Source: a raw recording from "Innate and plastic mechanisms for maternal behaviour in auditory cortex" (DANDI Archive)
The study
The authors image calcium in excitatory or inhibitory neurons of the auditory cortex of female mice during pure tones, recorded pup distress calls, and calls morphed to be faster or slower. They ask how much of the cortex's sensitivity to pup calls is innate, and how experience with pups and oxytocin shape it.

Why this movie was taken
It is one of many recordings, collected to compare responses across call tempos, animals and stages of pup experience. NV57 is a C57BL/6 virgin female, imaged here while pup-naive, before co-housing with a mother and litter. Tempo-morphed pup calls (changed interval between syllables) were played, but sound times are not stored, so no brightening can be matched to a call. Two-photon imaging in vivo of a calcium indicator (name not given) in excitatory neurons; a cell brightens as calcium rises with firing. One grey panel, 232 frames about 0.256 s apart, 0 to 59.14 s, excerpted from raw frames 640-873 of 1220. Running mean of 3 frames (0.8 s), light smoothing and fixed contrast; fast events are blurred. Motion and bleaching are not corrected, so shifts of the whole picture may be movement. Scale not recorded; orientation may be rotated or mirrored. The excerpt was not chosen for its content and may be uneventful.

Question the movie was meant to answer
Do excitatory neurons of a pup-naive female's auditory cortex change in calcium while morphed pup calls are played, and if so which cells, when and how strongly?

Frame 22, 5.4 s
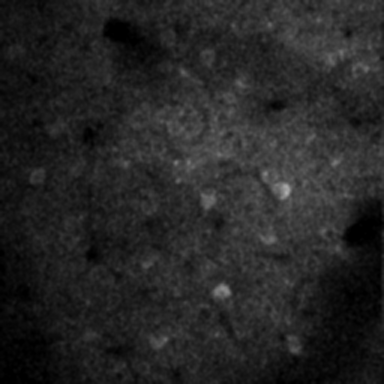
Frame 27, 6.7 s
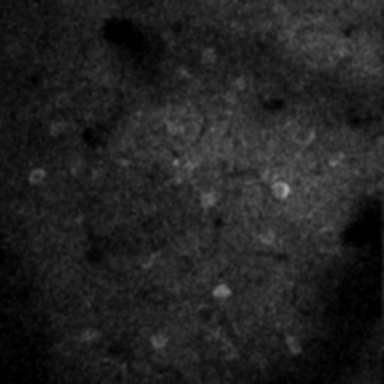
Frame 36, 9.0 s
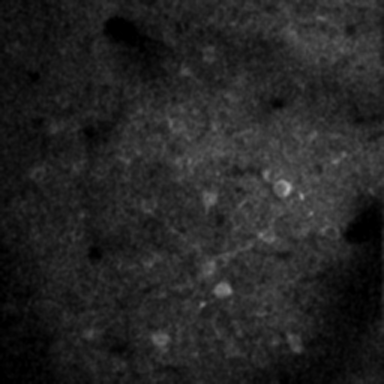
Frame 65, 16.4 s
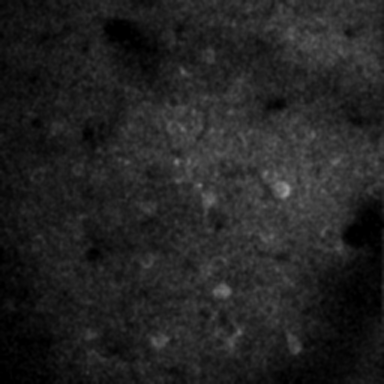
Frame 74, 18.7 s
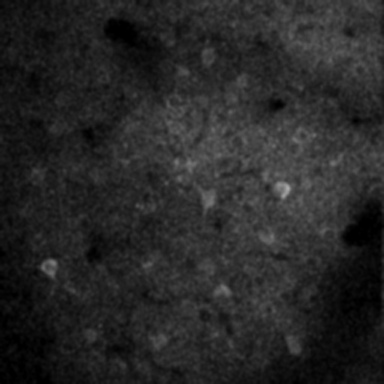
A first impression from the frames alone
The three-cell group may recur roughly every 10 s, including weak or partial events the notes treated as separate. Seen: the three cells rise together near 2, 12-14, 21 and 52 s. Weaker stirrings lie between: the soma with the thin process near 32.0 s, when the small neighbour also looks slightly brighter, then the upper-right soma by 32.8 s. Near 44.5 s the upper-right soma rises with a weak rise in the thin-process soma and none in the small neighbour. Taken together the events fall near 2, 12, 21, 32, 44 and 52 s, about 8-12 s apart, with very variable strength and membership. Inference: this could be a repeated external drive (a call block whose efficacy varies with tempo or adaptation), a slow arousal rhythm, or ongoing assembly activity. The spacing was noticed after the fact from few events and two of them are weak, so chance is a serious alternative.

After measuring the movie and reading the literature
Three cells brighten on a hidden 10-second beat
In one mouse, three auditory-cortex neurons brighten together about every ten seconds, and the steadiest of them keeps the same beat, counted from the start of the file, in 16 of 17 cycles across three recordings, as a response to a repeating experimental trial (probably the played calls) would.

Two limits come first. Sound times are not stored, so no test here can show that a call was playing, and within the one-minute main clip the rhythm could be luck if its period is left free (p = 0.04 to 0.34).

The brightening itself is real. With drift corrected and local background removed, the soma with the thin process and the upper-right soma rise in 6 of 6 events, starting near 1.4, 11.5, 20.8, 31.5, 42-44 and 51.4 s. The small neighbour joins 4 of 6 and is at baseline near 32 and 44 s. An adjacent round cell does not follow them and motion does not track them (r = -0.05).

The record gave a sharper test. Call recordings last 820, 1220, 1620 or 2020 frames, each 20 plus a multiple of 400, which suggests 40-frame trials of 10.24 s. Events were therefore numbered by their place in the raw recording and compared with two other recordings of the same field in the same mouse. The thin-process soma rises in 6 of 6 cycles in the main movie (one late), 4 of 5 in rec_15981121, and 6 of 6 in rec_15981125, after the mouse had learned to retrieve pups. All three cells share one phase across the movies (p = 0.0005 to 0.0015), and of 36 cells and processes found blind in the field they rank first, second and third. Not every piece agrees: alone, the neighbour in 15981121 (p = 0.45) and the upper-right soma in 15981125 (p = 0.13) are not locked, and the main movie's whole population is not (p = 0.62).

A brain rhythm has no reason to keep step with the frame counter of separate recordings, whereas an experimental trial does. Trial-locked drive is about 93% likely. That the call is the drive is inferred, about 80%; equipment noise or startle remains possible, since movement in 15981121 peaks at the same phase. Averaging three frames can shift a rise by about one frame but cannot create the beat.

The claim covers three cells in one mouse. Two other call-movie animals gave weak population hints without a 40-frame best period, and the tone movie gave none.

A tempo code is only a lead: response shapes match best three trials apart (1st of 15 pairings), but with two trials per type and no counterpart in the later movie.

Sparse, variable sound responses are known (PMC12685297), and naive call responses are the source paper's subject by its abstract; its full text was unavailable. What is left is practical: the missing trial times look recoverable from the pixels.

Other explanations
1. Trial-locked equipment noise or a sound-triggered startle movement rather than the call: about 0.13. Cannot be run without logs. In 6121 motion peaks at phase 1 (0.30 against 0.18 elsewhere), which speaks for some trial-locked movement; in the main movie it is lower there (0.135 against 0.199), and trio against motion r = -0.05, 0.10, -0.10.
2. Slow arousal rhythm or ongoing assembly: about 0.04. Explains spacing and variable size within one clip but not common phase across three.
3. Chance: about 0.02. Viable for the main clip alone, not for the three-movie test (p 0.0005 to 0.0015), although the cells were first picked in the main movie because they looked periodic; the other two movies are independent of that choice.
4. Motion or focus artefact: about 0.01. Control cells next to the trio are flat.
Processing: a running mean of 3 frames and 0.9 px smoothing can move a rise about one frame earlier and blur it, but cannot make a 40-frame beat in 3 of 36 ROIs; a single-plane image can miss out-of-plane signal; excerpting leaves only 4 to 6 cycles per clip and the raw-frame numbers rest on the captions.

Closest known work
Nearest opened: PMC12685297 (passages): repeats of a sound activate differing sparse ensembles in mouse auditory cortex under two-photon imaging; same variable membership, but with tones and known sound times. PMC8387235 (opened, a check, passages): call responses in virgin auditory cortex rise during co-housing, by tetrodes and photometry, not imaged single cells. PMC13321355 (opened, a check, passages): maternal experience and brain-wide call responses. PMC7677212 (not openable; abstract via record): same dataset and subject. PMC2214813 (abstract opening only): sparse sound coding. Left as new: only that trial times missing from the files appear recoverable from the pixels, at raw frames near multiples of 40, in NV57.

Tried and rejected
Could not be run: comparison with sound times or all 1220 frames. Came out against: main-movie population locking absent (p = 0.99; 0.62); free-period test on the clip weak; neighbour in 6121 p = 0.45, upper-right in 6125 p = 0.13, thin in 6121 p = 0.10 alone; 6125 population p = 0.14; per-cell t test found no cell at mod 1 in 6121 or 6125 and none in other animals (few trials, and its pre-window overlaps early rises). No 20-frame locking. The earlier pooled p of 0.00025 to 0.001 used hand-grouped events and is replaced by a check. First registration failed on a library argument and was rewritten.

